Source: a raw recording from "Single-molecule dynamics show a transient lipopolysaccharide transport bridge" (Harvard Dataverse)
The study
Single-molecule TIRF movies of bacteria, inferred to be live Escherichia coli, each with one subunit (LptA, B, C, D or E) of the machine that carries lipopolysaccharide (LPS) from the inner to the outer membrane labelled with dye. Other recordings in the collection involve induced LptC variants or LpxC inhibition, with controls.

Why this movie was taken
It is one of many recordings of untreated cells, collected at 0.1 s per frame to track labelled subunits. Yellow to white is LptC, the inner-membrane-anchored subunit; tag and dye are unknown. Blue is cell bodies from one inverted phase-contrast still taken about 16 s earlier and repeated in every frame, so it cannot show change and may be slightly offset. Only the cell side next to the coverslip is lit. The 150 frames cover 0 to 15.2 s, the start of a 51 s recording; no stimulus is recorded. The field is a spot-rich 30.7 µm crop, 0.080 µm per pixel, smoothed and background-subtracted, with fixed contrast and no bleach or drift correction. Bright objects saturate. Spots can vanish by bleaching, blinking or leaving the lit zone; some may be dye on the glass.

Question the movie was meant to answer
Where are the LptC spots relative to the cells, and how does each behave in position and brightness over time?

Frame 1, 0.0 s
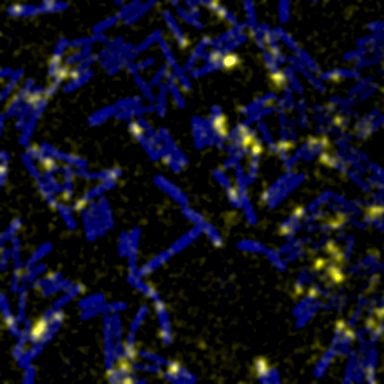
These E. coli are rod-shaped cells with two membranes, and they have to keep supplying the outer one with lipopolysaccharide made at the inner one. Other work shows how: the ABC transporter LptB2FG uses ATP to pull LPS out of the inner membrane and pushes it through LptC, then LptA, to LptDE, which inserts it into the outer surface. LptC is held by a single transmembrane helix, with its LPS-binding domain in the periplasm. An LptC outside a bridge should diffuse in the inner membrane within fractions of a second, whereas one locked into a bridge, tied to the slow-moving outer membrane, should stay nearly still. The recording can therefore ask which spots wander and which persist.

At the start, LptC signal is very uneven among cells. Many rods show only faint, diffuse signal, while others carry discrete spots along the body or near an end, including the tip of an isolated rod near the centre. The brightest saturated patches probably hold several labelled molecules or unresolved neighbours, so they need not be single bridges. In the crowded group on the right, some bright spots lie between cell outlines and could be dye on glass, or LptC in cells the earlier still misplaces. One frame cannot yet separate bound from mobile LptC.

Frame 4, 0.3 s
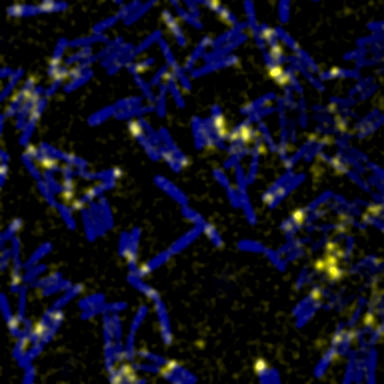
LptC is already sorting into spots that hold their place and spots that do not, as expected if only part of the pool is tethered. Spots at the end of one mid-field rod, in the cell group beside it and on a rod near the lower edge stay within about a spot width through 0.3 s. Bridge-bound LptC would do this, but so would dye on glass or slowly moving clusters, and 0.3 s is too short to call them bound.

Elsewhere the signal turns over within one or two frames. The very bright spot at a rod's end in the upper field dims progressively and is nearly gone, probably several labels bleaching or dispersing. On the isolated central rod, the tip signal disappears as another appears about 1.6 µm inward. That is a large step for a membrane protein in 0.1 s, so these may be different molecules. Diffuse signal in many rods probably includes LptC moving fast enough to blur during exposure.

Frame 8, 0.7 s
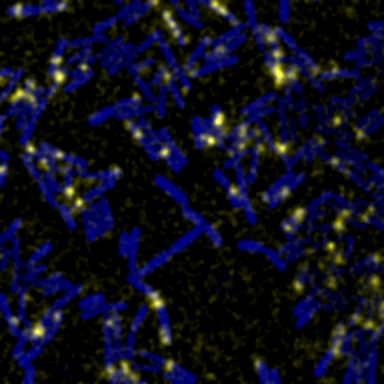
Most of the LptC seen here is still exploring the inner membrane, and several spots that looked settled have now let go. The end spots I listed as holding place, on the mid-field rod and the rod near the lower edge, dim and spread within a few frames, so they were probably transient crowds of mobile molecules rather than stable bridges, though bleaching may contribute. One spot in the lower-left group does stay within about a spot width, despite flickering, and remains a candidate for tethered LptC.

In the crowded right-hand group, the bright patch between outlines keeps changing shape to 0.5 s, then largely breaks up by 0.7 s. Dye fixed on glass could blink or bleach but should not rearrange, so mobile LptC in cells the still misplaces is likelier. The isolated central rod goes nearly dark by 0.6 s, while the curved rod below brightens. Because only the coverslip side is lit, molecules circling the rod can produce both changes.

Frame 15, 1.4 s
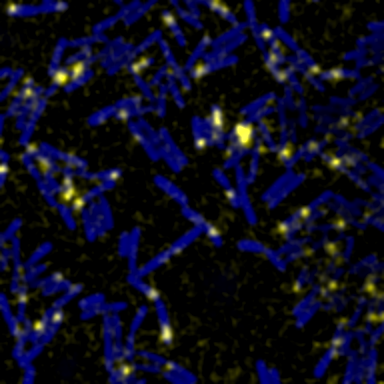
LptC keeps redistributing in the inner membrane. In the mid-field cell cluster, faint, diffuse signal at 0.8 s resolves into several separate spots by 1.0 s, then a saturated patch forms by 1.2 s that still changes shape at 1.4 s. This is far too quick for new synthesis, so several labelled molecules probably gathered on, or rolled round to, the lit side of a cell; dyes leaving a dark state could contribute. Brightness alone does not show that bridges have assembled. The chain of spots in the upper cell group does the reverse, staying bright to about 1.0 s and then fading, by dispersal or bleaching.

A few sites change less. The lower-left candidate flickers but is back at nearly the same place, so slow, possibly tethered LptC remains plausible there. A spot on a rod beside the new patch also persists, but stretches into two near 1.2 s, suggesting at least two molecules, not one fixed bridge.

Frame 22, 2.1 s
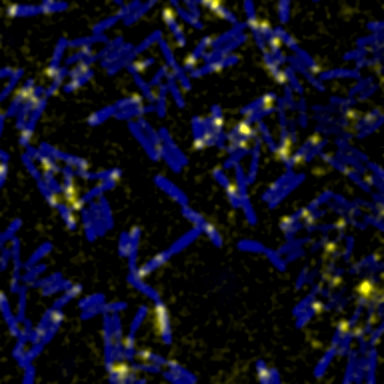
LptC now shows its two behaviours side by side, fast redistribution and local persistence, as expected if bridge capture holds only part of the pool. On the curved rod below the centre, signal at the end and mid-body fades to a faint spread by 2.0 s, then fills a streak along the cell at 2.1 s. Several molecules, or one sweeping far during the exposure, would give that. In the mid-field cluster the saturated patch thins to a smaller core with weaker spots around it, so that gathering was partly temporary.

By contrast, a spot on a short rod just below that cluster stays within about a spot width throughout. In the lower-left group, the flickering candidate I had been following fades and is lost by about 2.0 s. A fainter spot at the outer end of the same pair of rods keeps its place, as it has since the start, so it is now the better candidate for tethered or slow LptC there, though 2 s cannot establish bridge binding. Two spots among the crowded cells on the right hold still while one flickers; with unclear outlines there, dye on glass remains possible. A brighter neighbour intensifies as it shifts about 0.4 µm, which a single dye on glass could not do, so mobile LptC probably joined it.

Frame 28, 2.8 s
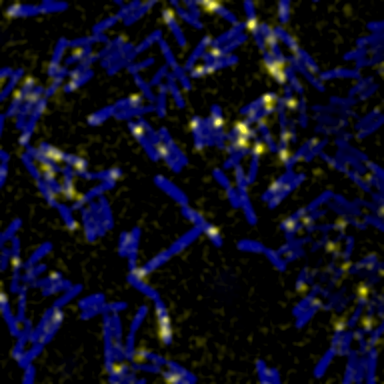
LptC shows a possible capture in this interval, and also a loss that weakens one of my earlier candidates. At a rod end at the lower edge of the mid-field cluster, a spot appears abruptly at 2.3 s and barely moves through 2.8 s. A diffusing LptC settling into a bridge would look like this, but so would a dye leaving a dark state; 0.5 s cannot separate them. Conversely, the spot I favoured on the short rod below that cluster vanishes by 2.2 s. Such an abrupt end fits bleaching, blinking or release, so it says little about how long bridges last.

The mobile pool keeps reshuffling. The cluster's saturated core spreads, then regathers as two spots by 2.8 s, while the streak on the curved rod condenses toward the cell end. A pair of nearly dark rods above the centre gains two spots that last from 2.6 to 2.8 s. One spot in the blocky cell group beside the cluster holds its place throughout despite dimming at 2.2 s, making it a better candidate for tethered LptC.

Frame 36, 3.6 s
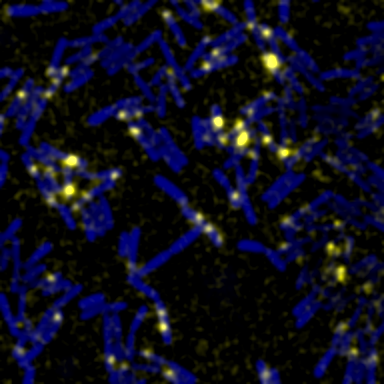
LptC keeps its split behaviour, and the best tethering candidate has now passed a longer test. The spot in the blocky cell group beside the mid-field cluster stays within about a spot width through 3.6 s and ends brighter, while its neighbours on the same cells come and go. Slow or bridge-held LptC fits, although the brightening suggests extra labels joined it, so it is probably not one molecule in one bridge. The possible capture I noted at 2.3 s flickers, then fades and shifts slightly by 3.5 s: a stay of just over a second, ended by release, bleaching or blinking. Of the two spots on the rod pair above the centre, one is lost by 3.1 s while the other persists.

Mobile LptC also gathers locally. In the upper cell group an irregular patch condenses into one compact spot by 3.2 s, and in the left group scattered signal gives way to two bright spots by 3.5 s. Such crowding could be chance overlap as molecules roam the lit membrane, so it need not mean bridge assembly.

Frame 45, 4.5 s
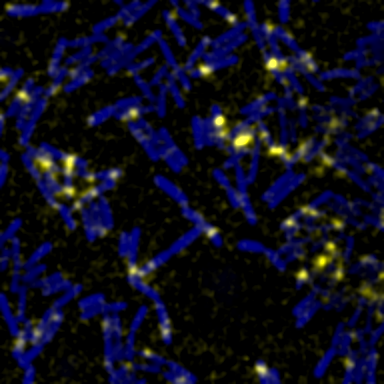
Mobile LptC gathers and scatters within about half a second, while a few sites stay occupied throughout, so persistence of a site and persistence of a crowd look like different things. On the isolated central rod, signal strung along the lower half gives way to a bright end spot by 3.9-4.1 s, which stays until 4.3 s, then dims and moves about 0.6 µm inward by 4.5 s. Several LptC molecules probably met at the pole and dispersed, though bleaching could share in the loss. In the left group the two bright spots part ways: the lower thins at 4.2-4.3 s into several weaker ones, as a chance crowd would, while the upper stays saturated in nearly the same place through 4.5 s, as slow LptC or a repeatedly filled site would.

The blocky-group spot remains within about a spot width, keeping it the best tethering candidate. The compact upper-field spot also stays put while briefly dimming and gaining a neighbour to one side, suggesting slow LptC with mobile company. In the crowded right-hand cells, one spot sharpens in place from 3.8 s, then weakens after 4.3 s; capture or blinking could explain it.

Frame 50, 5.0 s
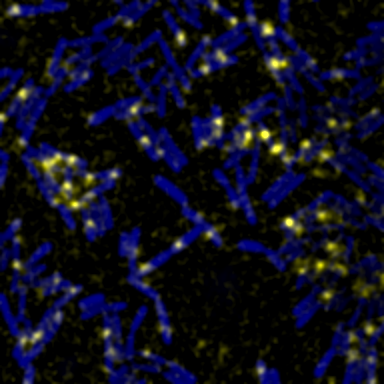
LptC crowds keep dissolving and re-forming in the inner membrane, and the best tethering candidate now looks like a site losing labels. The blocky-group spot keeps its position but dims from about 4.8 s. Loss in place fits bleaching or departure from a multi-label site better than one fixed molecule, whose signal should end in a single step.

In the mid-field cluster, the saturated core holds until 4.8 s, then breaks into weaker spots as one beside it brightens by 5.0 s. Molecules may have moved across, but separate cells or recovering dyes could give the same pairing. At the edge of the crowded right-hand group, LptC gathers abruptly at 4.8 s, resolves into two spots at 4.9 s and leaves one dominant spot at 5.0 s, much as chance meetings would.

On the rod pair above the centre, two spots become distinct around 4.7 s. One stays nearly still while the other shifts about half a micrometre by 5.0 s, suggesting different mobilities, although a 0.3 s stay does not show bridge capture.

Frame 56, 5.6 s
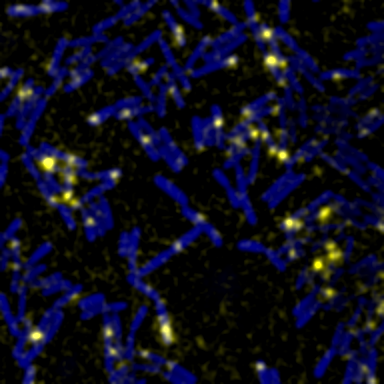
LptC keeps separating into brief visits and longer stays, and one of the longest stays so far ends here. The outer-end spot in the lower-left group, fixed within about 0.1 µm since the start, fades in place from 5.0 s and is gone by 5.4 s. An unsaturated spot, still for five seconds, is what tethered or very slow LptC should look like; bleaching or blinking would end it this way, and so would release followed by fast diffusion. Nearer the middle of that group, a pair of spots becomes one compact spot by 5.3 s.

Elsewhere crowds condense. In the left group, scattered LptC gives way to one saturated spot by about 5.3 s that holds through 5.6 s, while neighbouring signal thins. On the curved rod below the centre, signal brightens into a streak at the same cell end as before 2.8 s, probably several mobile molecules meeting at the pole again. One rod end beside the crowded right-hand group lights at 5.4 s and is dark again by 5.6 s, consistent with fast diffusion or blinking.

The blocky-group spot stays in place and has not kept dimming, so my reading of steady label loss was premature; fluctuation at a persistent site fits better. In the mid-field chain, one bright patch resolves into two by 5.2 s and the outer becomes dominant, arguing against a single fixed bridge.

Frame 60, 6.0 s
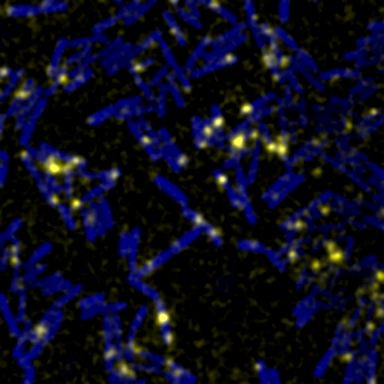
LptC keeps trading places between crowds and isolated sites. On the curved rod below the centre, the streak condenses into one compact spot by 5.7 s, then by 6.0 s its core has crept about 0.5 µm inward while a weaker spot separates toward the pole. At least two labelled molecules or groups probably met there and parted. The left group's saturated spot breaks up by 5.9 s and partly regathers by 6.0 s, and the lower-left spot spreads and dims, so both looked more settled than they were.

The rod end below the mid-field cluster, dark at 5.6 s, gains a spot by 5.8 s that barely moves through 6.0 s: possible capture, polar confinement or a recovering dye. The blocky-group spot still holds its place, now with a neighbour. In the crowded right-hand group, one spot fades without moving, as bleaching of slow LptC would look, although dye on glass remains possible.

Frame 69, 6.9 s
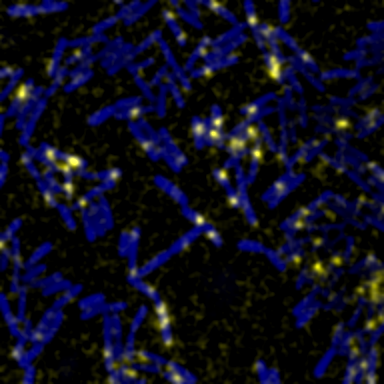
LptC at the best tethering candidate goes nearly dark and then returns to the same place. The blocky group's upper spot drops to about a quarter of its brightness at 6.2-6.3 s, is back within about 0.1 µm of its old position by 6.4 s and holds through 6.9 s, while neighbours brighten beside it. A dye recovering from a dark state would do this, as would fresh LptC filling the same site; either argues for a fixed site rather than a passing crowd, and the near-complete loss suggests few labels at that moment.

The possible capture at the rod end below the mid-field cluster has now lasted about 1.1 s. Its spot moves roughly 0.3 µm at first, then stays put from about 6.5 s, while a second persists farther along that rod. Bridge binding or polar confinement could explain this. In the crowded right-hand group, an unsaturated spot that had not moved since the start ends in one step at 6.7 s, as one dye bleaching would; it lies between outlines, so dye on glass is as likely as tethered LptC.

Elsewhere LptC crowds dissolve and regather. The cluster's saturated core is nearly gone by 6.3 s, a bright spot to its right holds to 6.7 s and then vanishes, and in the upper cell group LptC condenses into a bright streak by 6.6-6.7 s.

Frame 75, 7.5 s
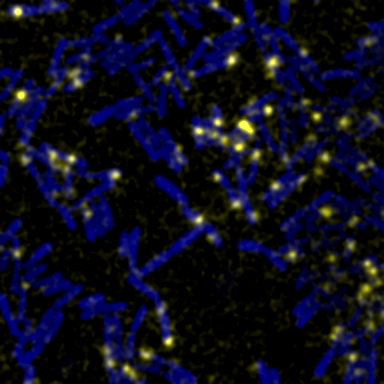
LptC in the mid-field cluster regathers within 0.1 s: two saturated spots form by 7.0 s, thin by 7.3 s, then one re-forms in the upper position by 7.4 s. Repeated crowding at nearby sites suggests that lit membrane in these label-rich cells keeps being revisited, though recovering dyes could contribute.

The possible capture at the rod end below the cluster, now about 1.7 s old, flickers but stays within about a spot width. The second spot on that rod also returns near its old place after dimming, so tethering or confinement remains plausible for both. In the blocky group, the upper spot holds still while its lower neighbours rearrange, separating one slow LptC site from mobile company.

In the upper cell group, the streak shrinks to a compact, persistent spot; a second above it lasts only from about 7.1 to 7.3 s. On the curved rod, the streak fades and signal ends at the pole, by movement or by uneven bleaching.

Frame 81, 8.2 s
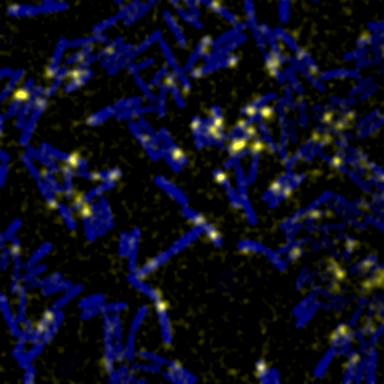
LptC in the mid-field cluster gathers at one site while leaving another. By 8.0 s a spot absent at 7.5 s has become saturated at the cluster's upper edge, and it dims within 0.1 s. The old core breaks into weaker spots as the lower site brightens, splits and becomes dominant by 8.2 s. Such quick, uneven exchange fits mobile molecules meeting, with blinking adding to it, better than bridge assembly. A spot beside that upper edge, however, holds its place throughout, as slow LptC would.

Below the cluster, the possible capture, about 2.4 s old, nearly vanishes and then returns brightly in place, but its partner along the rod fades, weakening the case for that one being tethered. The blocky group's upper spot flickers and ends where it began.

On the curved rod, signal leaves the pole by 8.1 s, and a spot about 3 µm inward brightens at 8.2 s. That is too far for one diffusing molecule, so probably other LptC. A spot midway along the isolated central rod stays put, though dimming.

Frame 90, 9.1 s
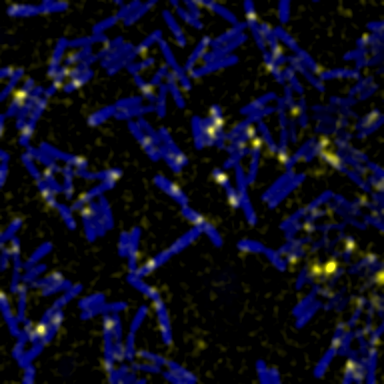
LptC at the rod end below the mid-field cluster is now one of the steadier tethering candidates: its spot stays bright and within about 0.1 µm throughout, roughly 3.3 s after it first appeared. Its partner along that rod returns near its old place by 8.4 s and peaks at 9.0 s, so I discounted it too early. Bridge binding fits both, but confinement or repeated visits could too. A longer case sits at a rod tip in the left group, where an unsaturated spot has kept its place since the start, about 9 s by now, while signal in neighbouring cells has come and gone.

The cluster itself empties quickly. Its dominant lower spot and the upper-edge pair are gone by 8.4 s, including the one I called slow, while one spot beside them flickers but persists. Several labels dispersing, with bleaching, would do this. In the blocky group, spots merge into a saturated streak by 8.6 s and separate again by 9.1 s, so neighbours obscure any fixed molecule.

Among the crowded right-hand cells, a diffuse patch becomes a row of spots, then two, one saturated at 9.1 s, probably mobile LptC meeting again. On the rod just left of them, end signal appears at 8.3-8.4 s and again at 8.8 s, as blinking or polar revisits would look.

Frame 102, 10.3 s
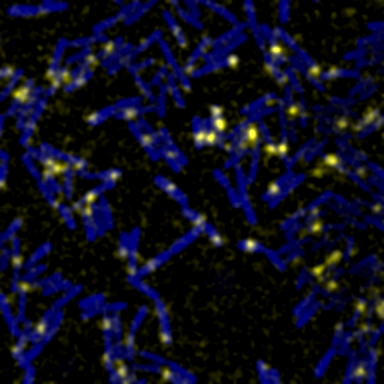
LptC on the rod below the mid-field cluster leaves both sites that had looked tethered. The end spot stays bright to about 9.6 s, then halves as signal shifts about 0.5 µm inward at 9.7-9.9 s. Its partner is bright at 9.6-9.8 s, just as the end spot is lost, then fades too, and by 10.1 s the rod is nearly dark. The inward shift suggests that some LptC was released back into diffusion, with bleaching or exit from the lit zone finishing the loss. This stay therefore lasted about 3.8 s, though that need not be the lifetime of one bridge. The rod-tip spot in the left group, by contrast, keeps its place throughout.

On the neighbouring pair of rods, a spot visible from 9.2-9.3 s creeps about 0.9 µm inward by 10.3 s, as slow but untethered LptC would. The curved rod left of the crowded cells lights near its pole by 10.1 s and holds for 0.2 s, possibly capture or dye recovery.

LptC in the crowded right-hand cells breaks up, regathers at 9.7 s and spreads again, while the mid-field cluster re-forms a saturated spot, consistent with mobile molecules meeting.

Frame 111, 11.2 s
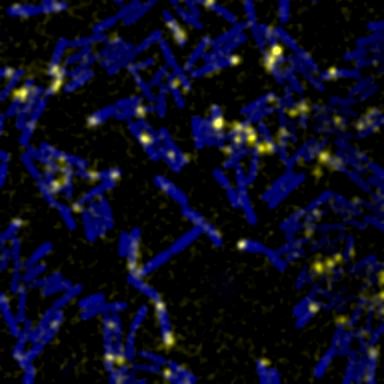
LptC near the pole of the curved rod left of the crowded cells keeps creeping outward, so the brief hold I called a possible capture at 10.1 s was a pause at most. Its spot dims at 10.4-10.6 s without disappearing, brightens from 10.7 s and reaches the tip by 11.1-11.2 s, having moved about 0.7 µm in 0.9 s through a run of intermediate positions. Slow diffusion into the pole fits this best; with the dimming, a second molecule joining or replacing the first remains possible.

In the blocky group, the lower spots thin from 10.6 s and are gone by 10.9 s, while the upper one keeps its place and stays bright. Losing its company without moving supports slow or tethered LptC there, although saturation hides its label count. The rod that went dark at 10.1 s stays dark, as bleaching or departure would leave it.

On the pair of rods beside it, LptC separates into two spots by 10.6 s and fades by 11.2 s. The crowded right-hand patch gathers by 10.8 s, then spreads into a weaker chain, again like mobile molecules meeting.

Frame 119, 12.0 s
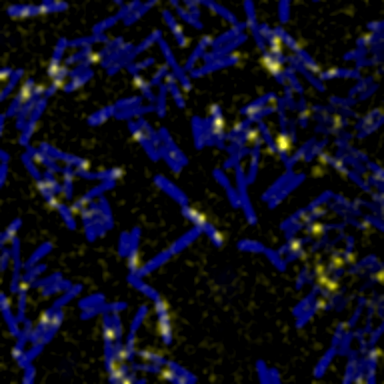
LptC on the curved rod left of the crowded cells stays at the pole until 11.7 s, then fades almost in place and is gone by 12.0 s. Its stay of roughly 0.9 s would fit brief capture or polar confinement, ended by bleaching, blinking or release. The brightness dip at 11.3 s shows that a single dark frame need not mean departure.

Two spots become clear just inside the crowded group, one from 11.3 s and one from 11.5 s, and both last through 12.0 s but behave differently. The later one stays nearly fixed, so tethering is plausible, though dye on glass is not excluded. The earlier one wanders over about half a micrometre while brightening, as slow but untethered LptC would. In the blocky group, the upper site dims around 11.7 s but brightens again in place, strengthening the case for slow LptC there.

The mid-field cluster thins while a saturated spot forms at its right edge by 11.9 s, and the lower curved rod's two spots spread into a streak, both as mobile molecules meeting and parting would look.

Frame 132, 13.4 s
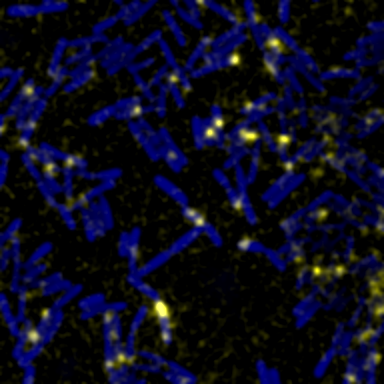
LptC at the rod tip in the left group, still in place since the start, is lost in this interval: after dips that recovered, its spot falls by about two thirds within one frame at 12.4 s and has faded out by about 13 s. A stay of some 12 s ending this abruptly fits bleaching of very slow or tethered LptC, though release cannot be excluded.

LptC in the saturated spot at the right edge of the mid-field cluster now behaves as a lasting site, so I read it too quickly as a chance meeting. It shifts about 0.3-0.4 µm by 12.4 s, then stays within a spot width through 13.4 s. Slow, clustered or bridge-held molecules would do this; saturation hides how many. The blocky group's upper spot also holds while a second becomes bright beside it.

Of the two sites inside the crowded group, the wandering one fades by 12.6 s; the other flickers in place to 13.0 s and is gone by 13.2 s, a stay of at least 1.5 s, ended by bleaching, blinking or release.

Elsewhere, visits are short. One rod end below the cluster lights at 12.2 s and again at 13.0 s in the same place, as polar revisits or blinking would look. On the lower curved rod, LptC shifts from a pole-side streak to one saturated spot farther inward, probably several mobile molecules meeting again.

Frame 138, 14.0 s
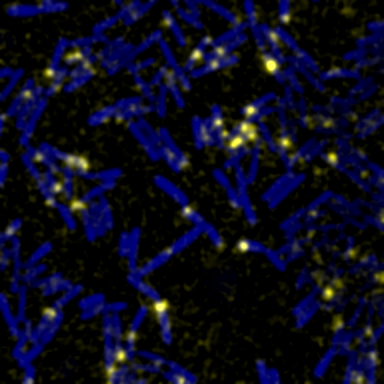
LptC is back at the pole of the curved rod left of the crowded cells, the pole that went dark at 12.0 s, and it stays there through 14.0 s, dimming near 13.7 s and then brightening. Repeated occupancy of one pole weakens the case that the earlier stay marked a single long-lived bridge; polar confinement with recurring visits, or a blinking dye, fits as well.

The lasting site at the right edge of the mid-field cluster stays bright to 13.7 s, then drops in brightness and shifts about 0.4 µm at 13.8 s, with a weaker spot remaining. That suggests several labels, with some lost by bleaching or departure, rather than one fixed LptC. In the blocky group the lower spot fades while the upper keeps its place, dimmer at 14.0 s.

LptC in the upper cell group briefly forms two saturated spots at 13.5 s, of which only the lower persists. On the lower curved rod the saturated spot dims in place until 13.9 s and partly recovers. The cluster's core scatters into several spots, as mobile molecules would.

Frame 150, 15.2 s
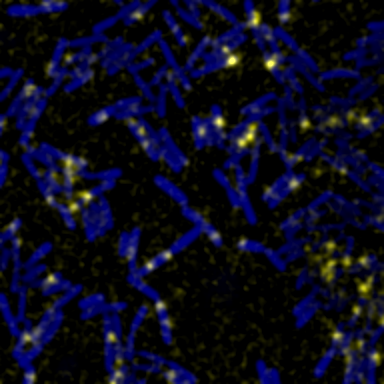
LptC in the blocky group ends this clip where my best case for slow or tethered LptC began: its upper spot regains brightness after 14.0 s and holds within about a spot width to 15.2 s. Its turnover of neighbours still leaves the label count unknown.

On the curved rod left of the crowded cells, the pole spot flickers, then halves within 0.1 s at 14.7 s and stays at that level without moving or vanishing, as two slow or confined LptC losing one label would look. On the isolated central rod, a spot at the tip at 14.2 s creeps about 0.9 µm inward by 15.0 s, suggesting slow motion rather than anchoring.

Elsewhere LptC keeps mixing. The lower curved rod's saturated spot splits, regathers by 14.6-14.8 s and disperses, while the crowded right-hand patch scatters. A saturated spot appears in the upper cells by 15.0 s, and the block-shaped pair below the mid-field cluster, dark at 14.0 s, gains a spot that vanishes at 14.8 s and returns nearby, through blinking or diffusion. Bridge binding remains plausible at a few sites, but is not demonstrated.

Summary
E. coli makes LPS at its inner membrane and exports it through LptB2FG, LptC, LptA and LptDE. Other work shows that LptC is anchored in the inner membrane and joins this bridge, so free LptC should roam while bridged LptC should be nearly still; in E. coli another inner-membrane protein, TolA, loses its free diffusion when a colicin ties it to outer-membrane proteins [PMC5852019]. Here LptC mixed both behaviours throughout 0–15.2 s, while its total signal fell by about a quarter, probably mostly by bleaching. Crowds gathered and scattered within tenths of a second, as in the mid-field cluster at 1.2, 7.0 and 8.2 s, probably mobile molecules meeting, with blinking and bleaching adding to it. Some LptC stayed put for one to four seconds, as at the rod end below that cluster (5.8–9.6 s), inside the right-hand group (11.5–13.1 s) and at the cluster's right edge (12.4–13.7 s). A few sites held far longer: the outer end of a lower-left rod (0–5.1 s), a rod tip in the left group (0–12.4 s) and the blocky group's upper site, occupied within about 0.1 µm from start to end apart from a 0.2 s dark gap at 6.2–6.3 s. Other LptC crept slowly, including on the central rod (14.2–15.0 s).

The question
Partly answered. Most LptC spots lie on cell bodies or ends; in the crowded right-hand group about half lie off the earlier still's outlines. Positions and brightness divide into rapid turnover (0.3–0.7, 7.0–7.5, 8.0–8.4 s), stays from about one second to the whole clip, and slow creep (9.3–10.3, 10.3–11.2, 14.2–15.0 s). About half of all followed spots last 0.3 s or less, yet about a hundred last 2 s or more, against a dozen expected from chance overlap when the frame order is scrambled. Several unsaturated fixed spots ended abruptly (6.7, 12.4 s), and one at the field's upper edge dimmed in two steps (4.0 and 9.0 s), as one or two labels would; other stays ended with a shift. The movie does not show which stays are bridges: dense labels merge, saturation hides counts, and bleaching, blinking, dye on glass or leaving the lit side can imitate binding or release. Stay times are therefore not bridge lifetimes.

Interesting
1. LptC holds a few fixed sites far longer than most spots last. The blocky group's upper site, dark only at 6.2–6.3 s, and the left group's rod tip, lost at 12.4 s, are the clearest. In one LptD recording of the same collection most spot-time is spent in stays of 2 s or more, against roughly a third in this and two other LptC recordings, as expected if only part of the LptC shares the outer membrane's stillness; label density and dye may differ, so this is only suggestive. Persistence is fairly sure, its cause unsure: bridges, bridge clusters or confined membrane. Test with sparse labelling, two-colour LptC–LptD imaging and a bridge-binding mutant.

2. Some LptC moves at intermediate speed, creeping about 0.7–0.9 µm in about a second. This could be LptC on LptB2FG without an outer-membrane link. Confidence is low, since molecules may have swapped. Test by co-tracking LptC with LptB or LptF, and by depleting LptA.

3. Label-rich cells crowd repeatedly while other rods stay mostly dark. Cells may differ in LptC amount, but labelling or contact with the lit zone may differ instead. The contrast is moderately sure, the cause open. Test with whole-cell fluorescence beside an independent LptC measure and membrane marker.

